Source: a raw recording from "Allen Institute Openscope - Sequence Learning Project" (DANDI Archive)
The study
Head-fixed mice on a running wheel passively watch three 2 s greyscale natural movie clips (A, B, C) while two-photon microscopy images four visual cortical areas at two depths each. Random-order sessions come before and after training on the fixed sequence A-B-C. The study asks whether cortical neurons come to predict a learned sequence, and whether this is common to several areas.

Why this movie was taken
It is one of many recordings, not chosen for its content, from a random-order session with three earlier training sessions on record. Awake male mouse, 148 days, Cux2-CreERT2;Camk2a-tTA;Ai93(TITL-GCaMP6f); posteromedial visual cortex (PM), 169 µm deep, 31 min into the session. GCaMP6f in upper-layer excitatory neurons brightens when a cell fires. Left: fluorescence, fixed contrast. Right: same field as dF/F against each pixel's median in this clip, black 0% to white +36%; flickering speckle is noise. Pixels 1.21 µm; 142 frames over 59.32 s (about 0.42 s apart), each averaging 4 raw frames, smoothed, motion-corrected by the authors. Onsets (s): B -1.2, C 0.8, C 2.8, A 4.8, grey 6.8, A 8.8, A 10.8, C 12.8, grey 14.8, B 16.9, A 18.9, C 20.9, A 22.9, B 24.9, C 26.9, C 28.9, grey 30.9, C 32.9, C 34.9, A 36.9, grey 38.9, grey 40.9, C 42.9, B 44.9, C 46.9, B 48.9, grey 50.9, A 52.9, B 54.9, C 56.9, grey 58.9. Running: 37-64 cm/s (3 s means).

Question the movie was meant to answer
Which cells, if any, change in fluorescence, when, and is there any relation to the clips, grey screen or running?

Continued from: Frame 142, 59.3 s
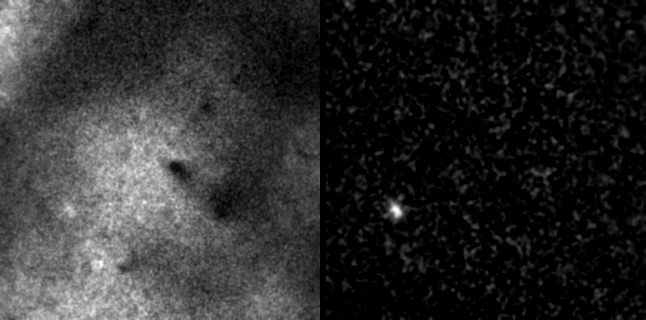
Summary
Upper layer 2/3 excitatory neurons in PM fire sparsely and in turn. Spiking lets calcium in, GCaMP6f brightens, and most cells return to baseline within one to three frames. Much of this firing is locked to the clips, each calling up its own relay of cells. In A, a site beyond the vessel-like gaps fires about 1 s in (all seven As), with a cell beside a gap (six of seven). A lower-margin cell follows at about 1.4 s and one bordering the dim upper region at 1.5-1.9 s (all seven). In B, an upper-region neuron fires about 1.2 s in, then a lower-margin cell at 1.6-1.9 s (all six Bs). In C, an early cell (0.4-0.9 s, ten of eleven) precedes a tapered cell, an upper-region cell and a lower-margin cell (1.1-1.7 s), then an edge cell (1.4-1.9 s); these last four fire in all eleven Cs. Other neurons fire in grey or without an evident repeat (16.0, 24.4 s). Diffuse dF/F follows clip phase too.

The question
Largely answered for the clips: about twenty cell-sized sites follow clip and phase beyond what shuffled clip labels give (p = 0.0005, the smallest 2,000 shuffles allow). The most selective exceed noise only during their own clip. Grey neither silences the field nor drives it reliably, though one edge cell was active in several grey periods (7.2-8.4, 40.4-41.2, 51.7-53.0 s). Running was continuous, so its effect is untested here. In a recording of the same field four days earlier, B's upper-region neuron still fired late in B while the mouse stood still, though less strongly. Nothing here demonstrates learning or prediction.

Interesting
1. Each clip's relay recurs after other clips, itself or grey. Particular scenes probably drive each cell, without needing prediction from the previous clip. I am fairly confident that the firing is stimulus-locked, less so that context has no effect on its strength. Averaging all trials by preceding clip, and playing scenes reordered within a clip, would test it.

2. Some cells are strongest around a clip's end or in grey. One near the lower margin peaks as C gives way to C, A or grey (2.9, 31.1, 37.0 s) but is weak after other Cs, and the edge cell fires for over a second in some grey periods. Last-scene drive with response delay, responses to change, or internal state could explain them. The firing is clear, its cause is not. Clips cut short, longer grey periods and pupil records would help.

3. Diffuse dF/F repeats a clip-specific course, falling late in every clip. Clip and phase explain about 65% of its variance (shuffle mean 37%), and the same course appears in this field at rest and at greater depth in this mouse. Running movement is therefore an unlikely cause. Its absolute size is almost equal over dark gaps and bright tissue, which fits distant out-of-focus neuropil or stray screen light better than local neuropil. I cannot separate these two. Imaging with the excitation laser off while the clips play would.

